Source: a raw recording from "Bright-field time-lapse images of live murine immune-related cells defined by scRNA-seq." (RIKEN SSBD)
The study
The depositors filmed single live mouse cells in bright field, then isolated them with an automated cell picker and profiled them by single-cell RNA sequencing, which gave each cell its type. One set covers three cell lines (T cell, leukemia, hematopoietic progenitor); the other covers primary peripheral blood mononuclear cells (CD4+ T, CD8+ T and B cells).

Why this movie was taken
It is one recording of many, in a collection that pairs each cell's label-free appearance over time with its sequencing-defined type. This cell was typed as a primary B cell. No treatment, stimulus or control is recorded; medium, temperature and substrate are unknown. Greyscale transmitted light, Nikon Ti2-E inverted microscope, 20x objective, one focal plane. Brightness is optical contrast and depends on focus; there is no reporter. 30 frames, 1 min apart, 0 to 29 min. The field is a 32 x 32 µm crop, enlarged 4x (0.08 µm per pixel as shown), with one fixed contrast and no frames dropped or averaged. The crop appears to be re-centred on the cell in each frame (inferred), so travel across the dish cannot be read. Any other cell in view is of unknown type.

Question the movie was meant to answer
What do the outline, size, internal texture and optical contrast of this B cell look like over 29 min, and do any of them change?

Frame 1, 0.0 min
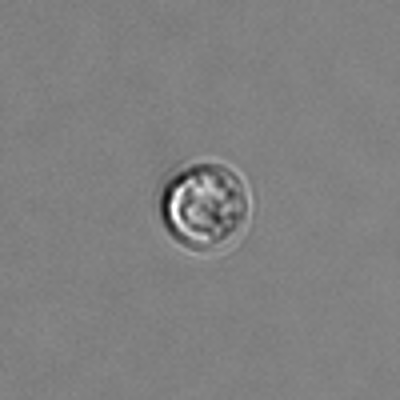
This primary mouse B cell is at rest in shape: a nearly round lymphocyte about 7 µm across, with a smooth margin and no lamellipodium, uropod or blebs in this focal plane. That size suits a small, unactivated B cell, since activated blasts are usually clearly larger, although one frame cannot establish activation state.

In small lymphocytes generally, a nucleus rich in condensed chromatin fills most of the cell, leaving a thin rim of cytoplasm with a few mitochondria and vesicles. Cortical actin, tied to the membrane by ERM proteins, holds the surface taut, and ion pumps keep volume steady. Chemokines or B-cell receptor engagement can loosen this cortex, letting the cell polarise, crawl or spread.

Without a label, contrast comes from refractive index and focus. The mottled interior probably combines chromatin clumps with overlying organelles, but no nuclear boundary can be assigned; the strong crescent along one side may be partly optical, from oblique light or tilt. The sharp, continuous edge and contrasted interior suggest an intact membrane, without proving viability.

With no recorded stimulus, the movie asks whether this cell holds its volume, cortex and internal arrangement over 29 min, or polarises, swells, shrinks or blebs.

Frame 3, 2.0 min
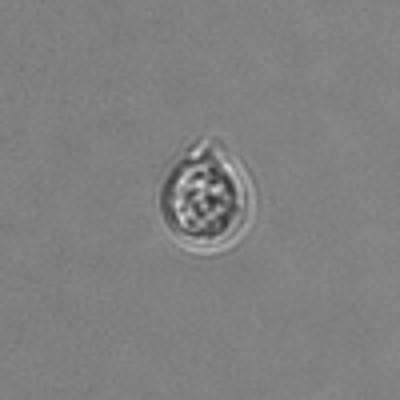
The B cell breaks its round symmetry, becoming a teardrop: it is still round at 1 min, but by 2 min one pole has drawn out into a pointed tip, roughly 1.5 µm beyond the former outline, while the opposite side stays rounded. So the resting shape at the start was not fixed.

A change within a minute is too fast to need new gene expression. It probably reflects local cortical remodelling, with actin pushing the membrane outward or myosin II squeezing the body behind a weakened patch. The tip's taper argues against a simple pressure-driven bleb, which is usually domed. It could be an early pseudopod, a uropod, or membrane held at an adhesion point; without readable travel, front and rear cannot be assigned.

The interior turns more evenly granular and the strong side crescent fades. The cell may have rolled or shifted in focus, so this does not show that chromatin or organelles rearranged.

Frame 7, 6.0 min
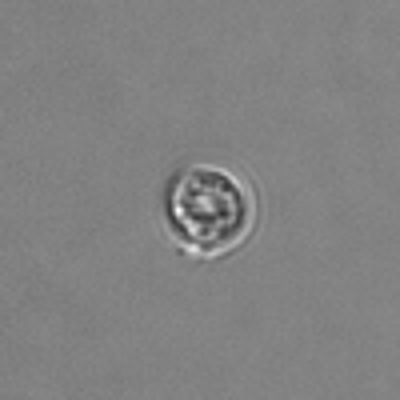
The B cell takes its pointed tip back and returns to a nearly round shape, so the teardrop did not become a lasting front or tail. The tip is gone by 3 min, leaving a slightly oval body, and the cell stays about 7 µm across to 6 min, with no obvious swelling or shrinkage. Such quick loss fits a short-lived protrusion whose actin disassembled, or was pulled in by myosin II as cortical tension recovered. However, the cell may have rolled and hidden the tip above or below the focal plane.

Rolling or refocusing is a real possibility because the internal texture is rearranged every minute. At 4 and 5 min the granular interior sits off-centre beside a smoother crescent, possibly organelle-poor cytoplasm next to an eccentric nucleus, but partly optical; by 6 min the crescent has narrowed.

At 6 min a tiny spot appears at the margin, roughly opposite the lost tip. It could be a new small protrusion, the old tip seen after rotation, or an attached particle.

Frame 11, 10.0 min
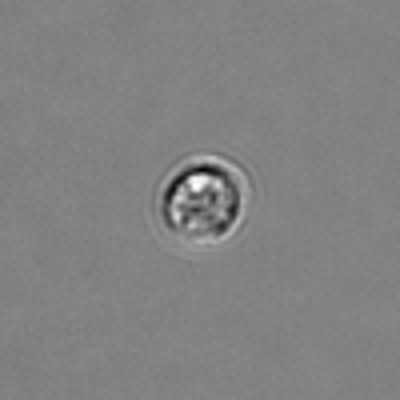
The B cell keeps its compact, rounded form and makes no second teardrop, so its cortex seems to hold tension after the early tip was lost. It widens slightly at 8 min, by under 1 µm, but is narrower again by 9 min. Such a brief change could be a weak shape fluctuation or a turned, slightly oval cell, and gives no evidence of sustained swelling or spreading.

The margin is not wholly quiet. The spot seen at 6 min is gone by 7 min, so it never became a stable pole. At 9 min one shoulder loses its clear rim over 2 to 3 µm, and small knobs reach about half a micrometre beyond the body; they are gone by 10 min. They may be a short-lived ruffle or small blebs where the cortex loosened, or surface structures partly out of focus.

A dark internal patch and streaks along one flank look similar at 7 and 8 min, suggesting that some structures, perhaps organelles or surface folds, stay in view that long. The pattern is different by 9 min. At 10 min a strong rim covers one side and fades on the other, which favours rolling, tilt or refocusing over chromatin reorganisation, though organelle movement could contribute.

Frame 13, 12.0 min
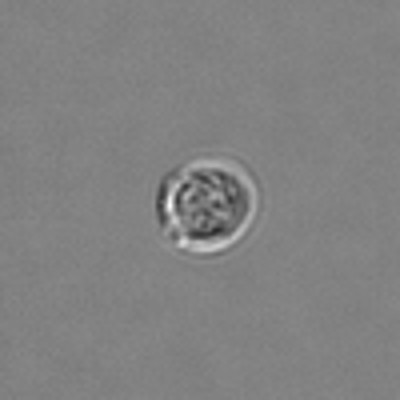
The B cell stays compact; the crescent that appears along one flank at 12 min is probably mostly an effect of the light rather than a new bulge. The crescent is roughly 1 to 1.5 µm deep and sharply set off from the round, granular body, but the whole outline is still just under 8 µm across, much as at 8 min. The rim has also been lopsided in nearly the same direction since the first frame, with similar crescents on this flank at 0, 1 and 3 min, even though the interior pattern changed from minute to minute. A bulge on a cell that turns should not keep to one side, whereas slanting light would. Cytoplasm gathered beside an eccentric nucleus, or a low swelling of weakened cortex, remains possible but is not needed.

The irregular spot at one end of the crescent is a better candidate for membrane activity. It lies at the margin, is absent at 11 min, and could be a fold or a small protrusion under 1 µm across, like the brief spot at 6 min.

The granular body stays about 6 µm across, so nothing indicates whole-cell swelling.

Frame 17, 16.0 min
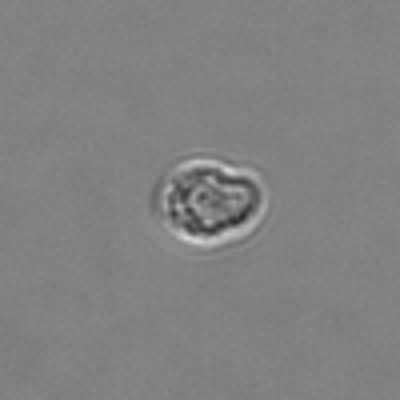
The B cell breaks symmetry a second time, pushing out a broad, blunt lobe. It is still rounded at 15 min; by 16 min the lobe, roughly 4 µm wide, makes the cell pear-shaped and about 8 µm long, with a notch on one flank where lobe meets body.

This probably reflects myosin II squeezing the body and driving cytoplasm, perhaps with part of the nucleus, into a region of weaker cortex; actin-driven extension is also possible. Unlike the tapered early tip, this rounded end would suit a bleb-like protrusion. Coarse granules lie toward the opposite end while a smoother zone runs into the lobe, which may mean organelles and nucleus are becoming polarised, but focus also affects this pattern. The body narrows slightly as it lengthens, which suggests redistribution rather than swelling.

The flank crescent is absent at 13 min and back at 14 and 15 min, again on the side opposite the future lobe and again without enlarging the outline. That repeated, fixed position fits uneven light better than a bulge that forms and retracts, so the lobe is the first clear change of shape since the teardrop.

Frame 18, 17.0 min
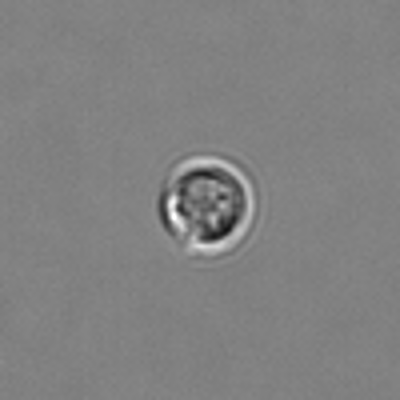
The B cell pulls in its broad lobe within a minute and rounds up again, so this second break in symmetry was also brief. By 17 min the notch is gone and the long axis has shortened from about 8 to 7.5 µm, while the short axis has widened by roughly half a micrometre. That fits cytoplasm flowing back into the body as actin and myosin II rebuild a tense cortex under the lobe; blebs in other cells are usually drawn in over 1 to 2 min (PMC4632591), so the speed is plausible. A roll that turned the lobe toward the viewer would more likely shrink the outline, but a focus change could blur that difference.

The granules now spread through a round interior, so the suggested polarity of nucleus and organelles did not last in view.

The flank opposite the lost lobe again shows a sharp crescent of reversed contrast. It has appeared on this side, in nearly the same direction, since the first minutes while the interior kept changing, so uneven light explains it better than a fold or bulge there. The small break in the rim at its end could still be a membrane fold or tiny protrusion.

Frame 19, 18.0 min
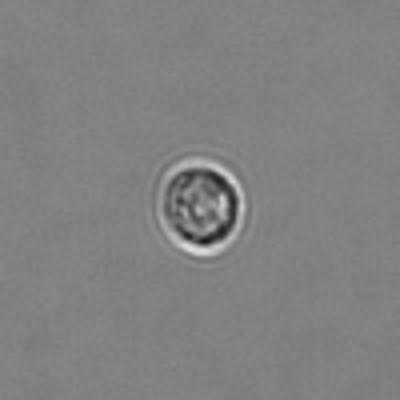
The B cell completes its return to a compact, slightly oval shape, with one continuous margin and no lobe, tip or notch. Its long axis now lies roughly at right angles to the former lobe, so the oval is not a leftover of that lobe. The granular body is still about 6 µm wide, while the outline across the crescent flank narrows by about half a micrometre.

The flank crescent and the small break in the rim beside it are both gone within this minute, and rim contrast has become more even all round. Because that crescent had kept to one side for most of the preceding 17 min, its loss probably means that the cell moved relative to the focal plane or the light, and not that a bulge was drawn back. A slight turn of an oval cell could account for the narrower outline. The break may have been a small fold that flattened as the cortex regained even tension.

The interior now shows a paler, mottled centre inside a dense border, with a short curved streak. It may be chromatin or overlying organelles, but the pattern again differs from a minute ago. With no clear swelling, blebbing or spreading, the second shape change seems to have been reversible.

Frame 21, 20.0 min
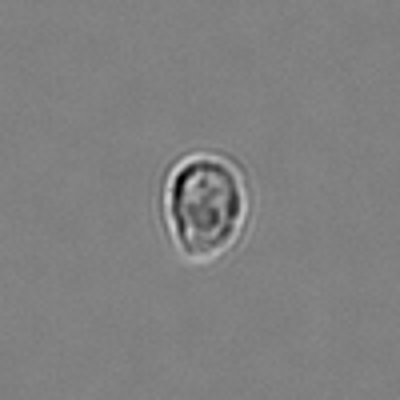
The B cell breaks symmetry a third time, first with a small flank protrusion and then by elongating as a whole. At 19 min the body is still round, but a ragged projection reaches about 1 µm beyond one flank, perhaps a small ruffle or cluster of tiny blebs, or attached debris. By 20 min it is gone and the cell is egg-shaped, over 1 µm longer and about half a micrometre narrower, tapering toward a pole roughly a quarter turn away.

Lengthening with narrowing suggests reshaping at near-constant volume, probably by myosin II squeezing the flanks while cytoplasm moves into the tapered end. The cell may also have rolled, so this end could be the 19 min protrusion enlarged or a new one.

A dense patch about 2 µm across now lies between the centre and tapered pole, possibly clustered organelles or part of the nucleus. Repeated symmetry breaking suggests an active cortex that has not yet settled on a lasting front.

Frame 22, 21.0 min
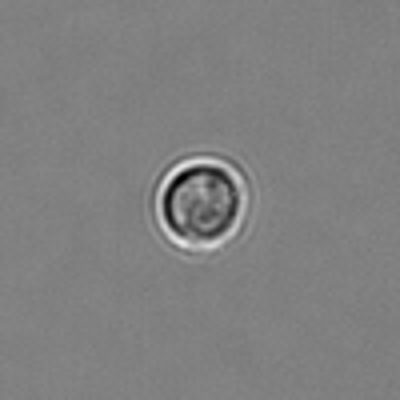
The B cell gives up its third elongation within a minute: the tapered end is drawn back and the cell is nearly round by 21 min. It shortens by about 1.5 µm and widens by roughly half a micrometre, the reverse of the previous change and consistent with cytoplasm returning to the body at near-constant volume. Actin and myosin II probably restored even cortical tension as the protruding end collapsed.

An end-on roll explains this less well, because turning an egg-shaped cell toward the viewer would shorten it without making it wider. The interior does not help to decide. A faint patch still lies toward the former tapered pole and a small dark spot toward the opposite side, but the overall pattern resembles that at 20 min no better than it resembles unrelated minutes, so the same structures cannot be followed with confidence.

A gap in the dense border remains near the retracted end, perhaps a last trace of it or uneven focus. The stronger, more even rim elsewhere may reflect rounding, but a focus shift could add to it. The cell has still not kept a lasting front.

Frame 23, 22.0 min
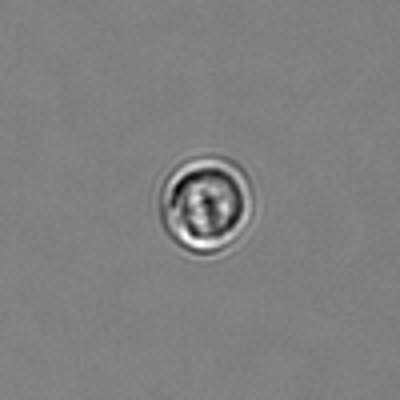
The B cell's granular body now sits off-centre, leaving a smooth crescent about 1 µm deep along the flank beside the retracted end. The gap left in the dense border at 21 min has widened into a step: one end of the border stops freely, and the other continues further inward. The outline lengthens by only about 0.4 µm on that side and is still 7 to 8 µm across, so this is not swelling.

A low bulge may be forming where the cortex was recently disturbed, with cytoplasm filling the space before organelles follow. Rim contrast reverses along this flank, so tilt could contribute. However, this crescent faces a direction some 60 to 90 degrees from the ones seen up to 17 min, and it adjoins the former taper, so it is less easily put down to the same uneven light.

The interior has changed too: a compact dark spot lies near the centre, with a band running toward the former tapered pole. The band may be organelles or a nuclear fold, but neither it nor the spot can be traced reliably to features of the previous minute.

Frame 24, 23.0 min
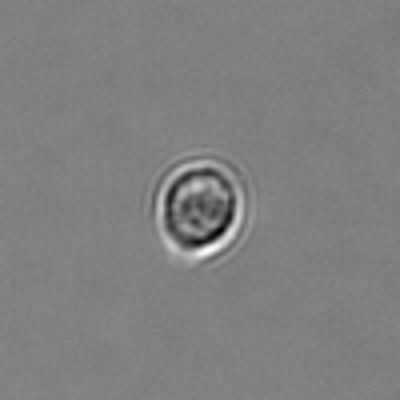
The B cell becomes oval, and its dense-bordered body now extends into the flank where the smooth crescent lay. The body lengthens by about 1 µm, to roughly 6.5 µm, with little change in width, while the outer outline grows only a few tenths of a micrometre. This suggests that contents moved into an existing low bulge rather than that the cell swelled, as happens when cytoplasm and organelles follow a bleb outward. But the step in the border has also closed and the rim contrast is almost uniform again, so loss of tilt could explain much of the change.

At the narrower end, the rim blurs into a faint haze reaching under 1 µm beyond the body. It may be a thin new protrusion or membrane fold partly out of focus, suggesting that the cortex there is still unsettled; attached debris is also possible.

The central dark spot and band have given way to a grey, mottled centre, with a paler zone toward the opposite pole. No nuclear movement can be inferred.

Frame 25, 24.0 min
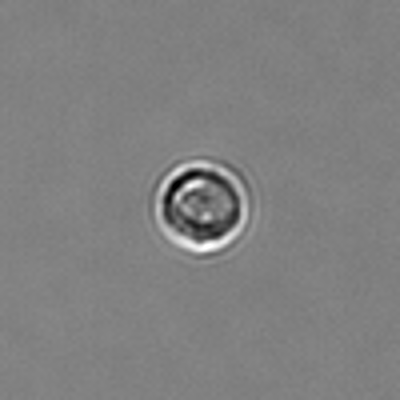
The B cell rounds up again: its dense-bordered body shortens by roughly 0.7 µm and widens by about 0.4 µm, ending near 6 µm both ways. Those opposite changes suggest contents redistributing as actin and myosin II even out cortical tension, without obvious swelling or shrinkage, although rolling an oval cell could give a similar outline.

The faint haze at the narrower end is gone, and only a small blunt corner remains on that side of the margin. If the haze was a thin protrusion or fold, it may have been drawn in to leave this corner, but detached debris or a focus change could also explain its loss.

A smoother oval region now lies off-centre, bounded by a pale streak on one flank and by a second dense arc toward the corner. A granular crescent about 1 µm deep separates that arc from the margin. This could be an eccentric nucleus with organelle-bearing cytoplasm beside it, but the interior has changed again within a minute, so a turned or refocused cell remains equally plausible.

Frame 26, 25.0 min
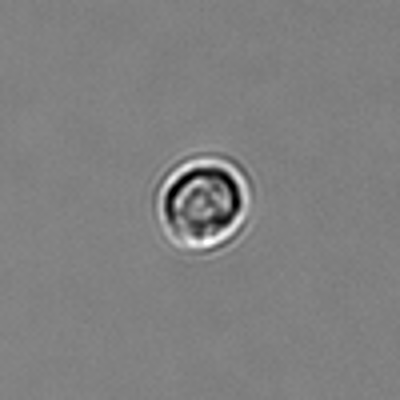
The B cell elongates again, more gently than before, toward the side next to the small corner seen at 24 min. It goes from nearly round, about 7.3 µm across, to a blunt oval of roughly 8 by 7 µm, with one flank flattened. Lengthening while narrowing again suggests reshaping rather than swelling, probably as actin and myosin II tighten the flanks and cytoplasm moves toward a softer patch of cortex.

At that end the dense border now opens over about 3 µm, and short dark and pale streaks run through the gap toward the margin. These could be membrane folds, small ruffles or organelles entering a low bulge. Much of the gap may instead be tilt, because the border has grown darker and thicker elsewhere.

The pale streak stays along the same flank, which argues against a large roll. A mottled, rounded region now lies off-centre beside it, perhaps part of the nucleus, but its boundary still cannot be assigned. One frame cannot show whether this end will last as a front or tail.

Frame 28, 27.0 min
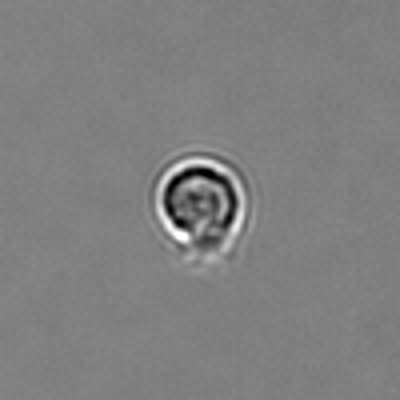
The B cell first takes back its gentle elongation, then breaks symmetry again with a ragged protrusion on roughly the side where the dense border opened at 25 min. By 26 min it is round, about 7 µm across, with only a shallow dent on one flank. By 27 min the rim is interrupted over about 3 µm, and a faint, uneven projection reaches roughly 1.5 µm beyond the body, which otherwise keeps its width.

The projection's low contrast suggests thin cytoplasm with few organelles, probably an actin-driven ruffle or a cluster of small blebs where the cortex has loosened; part may simply lie out of focus. A dense patch and a pale streak at its base could be cytoplasm or organelles entering it, or membrane folds. Leakage through a torn membrane is possible, but the rest of the cell keeps its contrast and size, which argues against gross rupture.

Reappearance near the 25 min opening hints at a persistently weak cortical patch, although rolling prevents confident matching.

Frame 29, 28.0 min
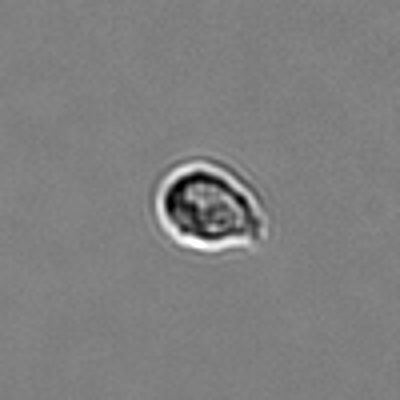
The B cell polarises more strongly than at any earlier time point, changing from a round body with a ragged edge to a pear shape within a minute. It reaches about 9 µm long while its body narrows to roughly 6.5 µm, so this is again reshaping without clear swelling. Myosin II is probably tightening the flanks and driving cytoplasm toward the tapered end; the slight concavity beside the tip fits local constriction there.

The 27 min gap has closed, and the new frayed tip lies about 60 degrees round the margin. The cell may have turned with the same protrusion, or resealed that cortical patch and loosened another. The restored rim and strong interior contrast further weaken the idea of a torn membrane.

A dark curved band now separates a pale region from a mottled, rounded one nearer the taper. This could be a nuclear fold or grouped organelles, but no nuclear boundary is clear. The shape resembles a polarised lymphocyte's hand-mirror form, though front and tail cannot be assigned.

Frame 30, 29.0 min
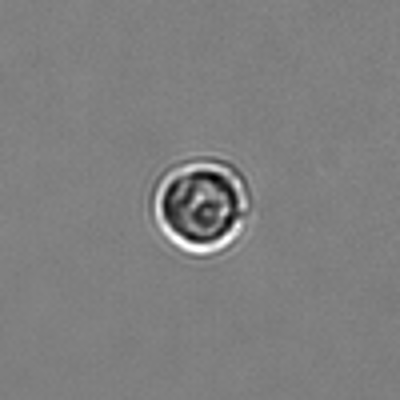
The B cell gives up its strongest polarisation within a minute, shortening from about 9 to 7.5 µm and widening until it is nearly circular. As before, this suggests that actin and myosin II pulled the tapered end in and evened out cortical tension, with no obvious net swelling. An end-on roll could shorten the outline but would not widen it.

A narrow break in the rim, about half a micrometre wide, remains close to the former tip. It may be a remnant of the protrusion or a fold in slack membrane. A roughly 2 µm ring with a paler centre lies on the same side, where the mottled, rounded region was. It could be a nuclear feature or grouped organelles, and its rough agreement in position argues weakly against a large turn.

Over 29 min, the cell repeatedly breaks and restores symmetry while staying about 7 µm across when round. Its cortex appears active, but no stable front, sustained spreading or lasting volume change emerges. One property does change lastingly: the rim has become about four times stronger in contrast than at the start, mostly since 20 min, and more even all round. The cell probably shifted in height or became a rounder, stronger lens; internal texture varies too much with focus and tilt to establish lasting reorganisation.

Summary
This primary B cell repeatedly breaks its round symmetry and restores it. In B cells generally, ERM proteins tie cortical actin to the membrane and myosin II keeps it under tension (PMC6333714); a local loosening or contraction can then push out a protrusion. That probably explains the changes here, although no molecule was imaged.

The cell starts round, about 7 µm across. It draws out a pointed tip at 2 min and loses it by 3 min. It then stays mostly compact to 15 min, with only small marginal spots or knobs at 6, 9 and 12 min; the flank crescents of the first 17 min are probably mostly uneven light. A blunt lobe appears at 16 min and is gone by 17 min. The cell becomes egg-shaped at 20 min, rounds up by 21 min, and lengthens gently at 23 and 25 min. A ragged protrusion at 27 min is followed by the strongest elongation, about 9 µm, at 28 min. By 29 min the cell is round again. Larger elongations generally come with narrowing, so contents probably move while volume stays roughly steady. No lasting front or tail forms.

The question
The movie answers the question partly. The outline clearly changes, and reversibly: compare the round cell at 0, 24 and 29 min with the teardrop at 2 min, the egg shape at 20 min and the pear at 28 min. Size shows no sustained trend; the cell is about 7 to 7.5 µm across whenever round, although one focal plane cannot measure volume. Optical contrast does change lastingly: the rim is dim and lopsided to about 17 min, then becomes a strong, even ring, roughly four times stronger at 29 min than at 0 min. Another B cell on the same plate kept a strong, steady rim throughout, so this is probably not a drift of the whole plate; the cell may have shifted in height or become a rounder, stronger lens. Texture shows no trend that can be trusted: from one minute to the next the interior usually matches hardly better than frames far apart. Focus, tilt and rolling could cause that, so lasting rearrangement of nucleus or organelles is not shown.

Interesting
1. Larger shape changes cluster after 15 min, and rim contrast rises over the same period. The cell may be loosening from the substrate or changing height as its cortex becomes more active, but edges are also easier to see later. The clustering is fairly clear and its cause is unknown. Two B cells on other plates were already elongated or tipped in the first frame, so a quiet start is not general. Film many B cells in 3D for longer, varying temperature, light dose and substrate, with myosin II or Arp2/3 inhibitors.

2. Every clear elongation reverses within about a minute. The cell may start polarising but lack a cue or adhesion to stabilise a front. Confidence is moderate: those two other B cells, sampled just as slowly, show a pointed tip in many of their frames, whereas the same-plate cell stays round with brief small protrusions. This cell lies between them. Image membrane and F-actin in 3D every few seconds, with and without CXCL13 or ICAM-1.

3. From 20 to 27 min the taper, rim gap, low bulge, haze, corner, opening, dent and ragged protrusion all fall within about 60 degrees of the margin, before the tip at 28 min and the rim break at 29 min appear farther round. One cortical patch may stay weak, giving the cell a short directional memory although each shape reverses. Confidence is low to moderate, because the cell may turn and successive minutes are not independent. Track ezrin and F-actin alongside a surface bead that reports rotation.

